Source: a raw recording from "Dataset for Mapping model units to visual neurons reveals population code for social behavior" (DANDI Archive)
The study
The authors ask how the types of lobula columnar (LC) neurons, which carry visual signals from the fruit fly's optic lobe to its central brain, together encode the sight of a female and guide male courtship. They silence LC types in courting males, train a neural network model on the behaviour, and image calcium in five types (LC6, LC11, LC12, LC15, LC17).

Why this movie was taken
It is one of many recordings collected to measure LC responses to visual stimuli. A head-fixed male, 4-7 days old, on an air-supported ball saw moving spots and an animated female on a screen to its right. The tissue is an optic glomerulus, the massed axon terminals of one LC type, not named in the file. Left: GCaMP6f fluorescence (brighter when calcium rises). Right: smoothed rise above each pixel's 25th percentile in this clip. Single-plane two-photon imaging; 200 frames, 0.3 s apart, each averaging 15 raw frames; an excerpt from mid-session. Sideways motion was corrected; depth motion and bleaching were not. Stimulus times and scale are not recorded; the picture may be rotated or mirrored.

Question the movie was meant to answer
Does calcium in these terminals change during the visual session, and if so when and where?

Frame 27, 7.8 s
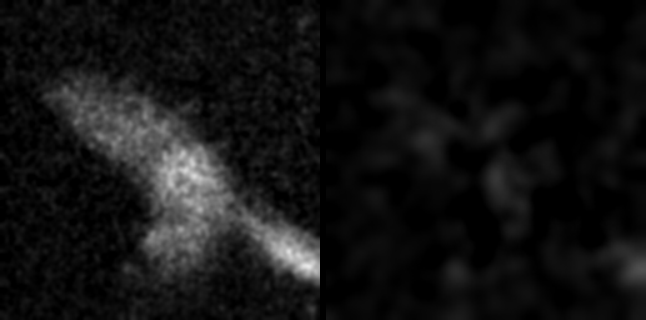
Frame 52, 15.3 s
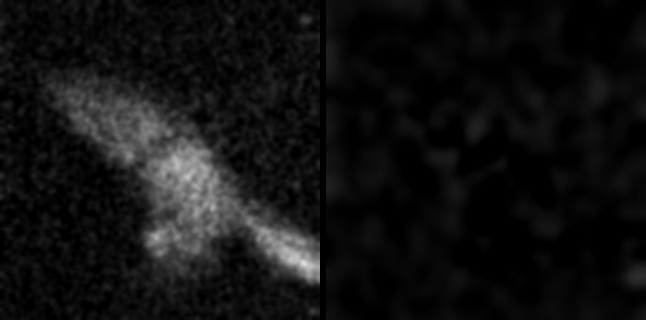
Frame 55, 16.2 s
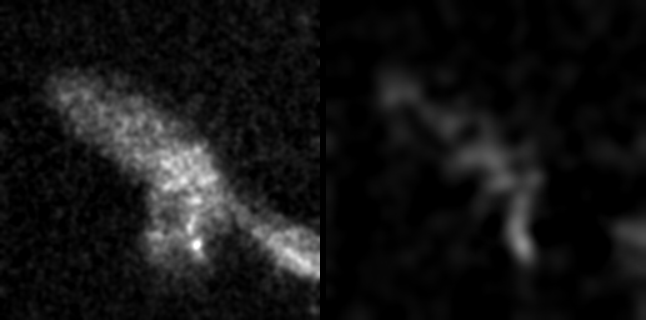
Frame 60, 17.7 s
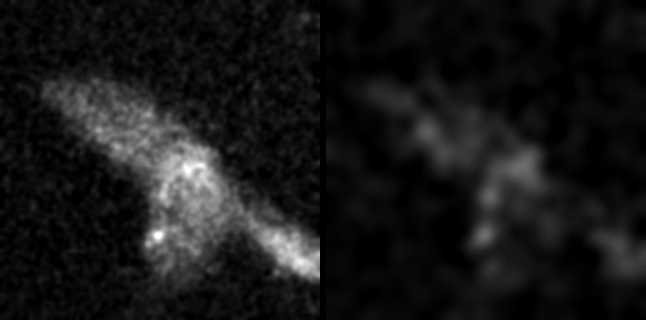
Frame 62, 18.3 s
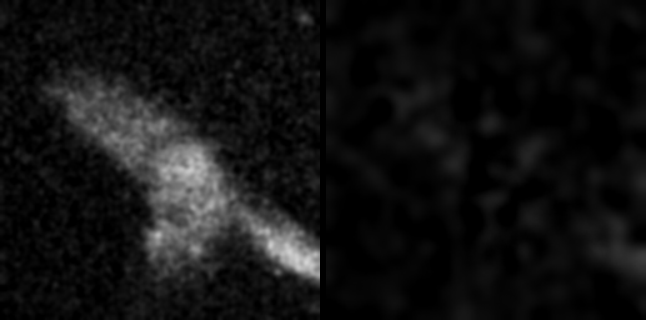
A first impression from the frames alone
Different terminal routes may come with activity in different parts of the axon bundle. At 16.2-16.8 s, when the path on the strand side of the lower lobe is active, the strand's rise lies nearer its upper edge as displayed. At 6.6-8.4, 17.7 and 28.5 s, with other routes active, it lies lower. At 39.9 s the strand's rise looks split lengthwise, with a weaker band beside the main one, and by 41.7 s a single narrow band is left. The notes treat the strand as one compartment. Inference: groups of axons may keep separate positions in the bundle, so ordering could persist up to the neck even if boutons are intermixed in the glomerulus. Main weakness: the patches lie near the mirrored picture border, and small residual motion could move them.

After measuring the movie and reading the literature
Axon bundle edge lights up alone once
In one of seven bursts of activity in a fly's visual nerve bundle, one edge brightened by itself, probably because particular axons were firing, but this was seen once in one animal and does not show that the bundle is kept in order.

Two tests that the interpretation needs cannot be run: there is no structural marker or depth record, and no second usable movie. The one repeat available inside this movie did not support it.

The strand carries the axons that feed this glomerulus. If different axons fire in different episodes, calcium should rise at different places across its width; if the strand merely moves sideways, both edges should move together.

Of seven active episodes, one, at 16.2-17.1 s, passes every test as a one-sided rise. The upper band rose while the lower did not, beyond any quiet window, before and after gain and shift were projected out. The upper edge moved out by 3.4 px and the lower hardly moved. Removing the strand's own quiet-frame motion patterns leaves it beyond all 67 quiet windows. So the reader's two stated refutations, a moving outline and a border effect, fail for this episode. But it is absent near the neck and clear only further out, at x 266-302, and shorter quiet windows occasionally mimic the edge signature.

The other parts are weaker. The lower edge swells at 28.5 s, but the band imbalance does not survive motion-mode removal. The 39.9 s split is clear only after overall brightening is removed. The low position at 6.6-8.4 s exists only near the border, and the one at 17.7 s is not supported.

The likely reading is that a few axons at the upper edge fired on their own, the ordinary behaviour of a bundle of individually tuned axons (inference). It is not evidence of order. The upper band went with the medial route in one of two medial-only episodes; in the other, about half as strong, it did not rise. Lateral episodes fell on no fixed side.

Could processing have produced it? Frame averaging and smoothing blur bands and do not by themselves brighten one edge. Rigid correction, however, cannot cancel the strand's own wobble, and a single plane cannot exclude a roll or depth change unlike those in quiet frames. The excerpt is about a minute of a long session, so rarity cannot be judged.

None of five other movies gave a usable repeat; focus changes dominate several of their strands. The source paper sums calcium over a hand-drawn glomerulus region, and the passages read contain no strand analysis. The nearest work, LC6 electron microscopy, finds axon order in the tract and at the glomerulus entrance indistinguishable from random relative to the lobula; the type here is unnamed. What is left as new is a single episode in one animal.

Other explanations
1. Non-rigid wobble, roll or depth change of the strand alone: about 25%. For: quiet U-L correlates 0.57-0.66 with fitted strand shift; strand motion barely follows body motion (r 0.27). Against: 0 of 67 windows match after the strand's own quiet modes are removed; lower edge still; glomerular motion modes predict -6, observed +27. A movement unlike any in the quiet frames is not excluded. Of four small spots three were steady, the fourth, near the border, rose by z 2.1.
2. Border mirroring: under 5% for 16.2 s (rise at x 266-302), but it may explain the 6.6-8.4 s 'lower' reading, seen only near the border.
3. Photon noise and selection: about 5%; beyond all quiet windows, but several episodes and positions were examined.
4. Off-target or out-of-plane fibres in the upper shoulder: a version of the best explanation, not testable here.
5. Fixed route-to-band order: about 8%. Upper-minus-lower by route: medial alone +29 (54-56) but -0.2 (108-111, weaker); lateral +13 (23-24), +10 (59-60), -23 (96); both -6 (95) and -22 (131-136). The upper edge also moves out at 59-61, a lateral episode (+3.1 px). So 1 of 2 medial-only episodes fits and lateral episodes fall on no fixed side.

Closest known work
Nearest: PMC7744102 (opened), EM of all LC6 axons. Axons intermingle on leaving the lobula; order relative to the lobula is weakly above chance just outside it, indistinguishable from random in the tract and at the glomerulus entrance, then weakly present mid-glomerulus. Same subject (axon position in tract and entrance); differs in being anatomical, in one known type, and without activity. Left as new here: only a single one-sided calcium episode in a strand of unnamed type.
PMC9849133 (opened): 20 types; axon-terminal topography in some (LC4, LC9, LC22, LPLC1, LPLC4, traces in LC16; LC10 and coarse LC6 from earlier work), none seen in 12 of 20. Terminals, not strand calcium.
PMC5293491 (opened, passages only): single LC cells overlap in the glomerulus; no obvious link to lobula position in most types.
PMC8270923 (abstract only): asks how uniform axon activity is within single olfactory glomeruli of Xenopus.

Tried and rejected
Mirror-axis detection from border noise was inconclusive. Whole-session correlation of U-L with medial-minus-lateral seeds: r 0.28 shift-removed, falling to 0.14 (p 0.08) without frames 53-59; medial alone kept 0.19 (p 0.006) shift-removed, but the raw index correlates negatively with the medial route (-0.19), so this is confounded by overall brightness. Rigid strand-shift fits are ambiguous because a one-sided rise looks like a shift, so edges were measured separately. Frames 108-111 as a within-movie repeat gave none. other2 as a repeat failed because of focus changes. Removing four strand modes makes several episodes look upper-weighted (23-26, 59-61, 94-95, 131-136), but most of these vary with the number of modes and were not counted.

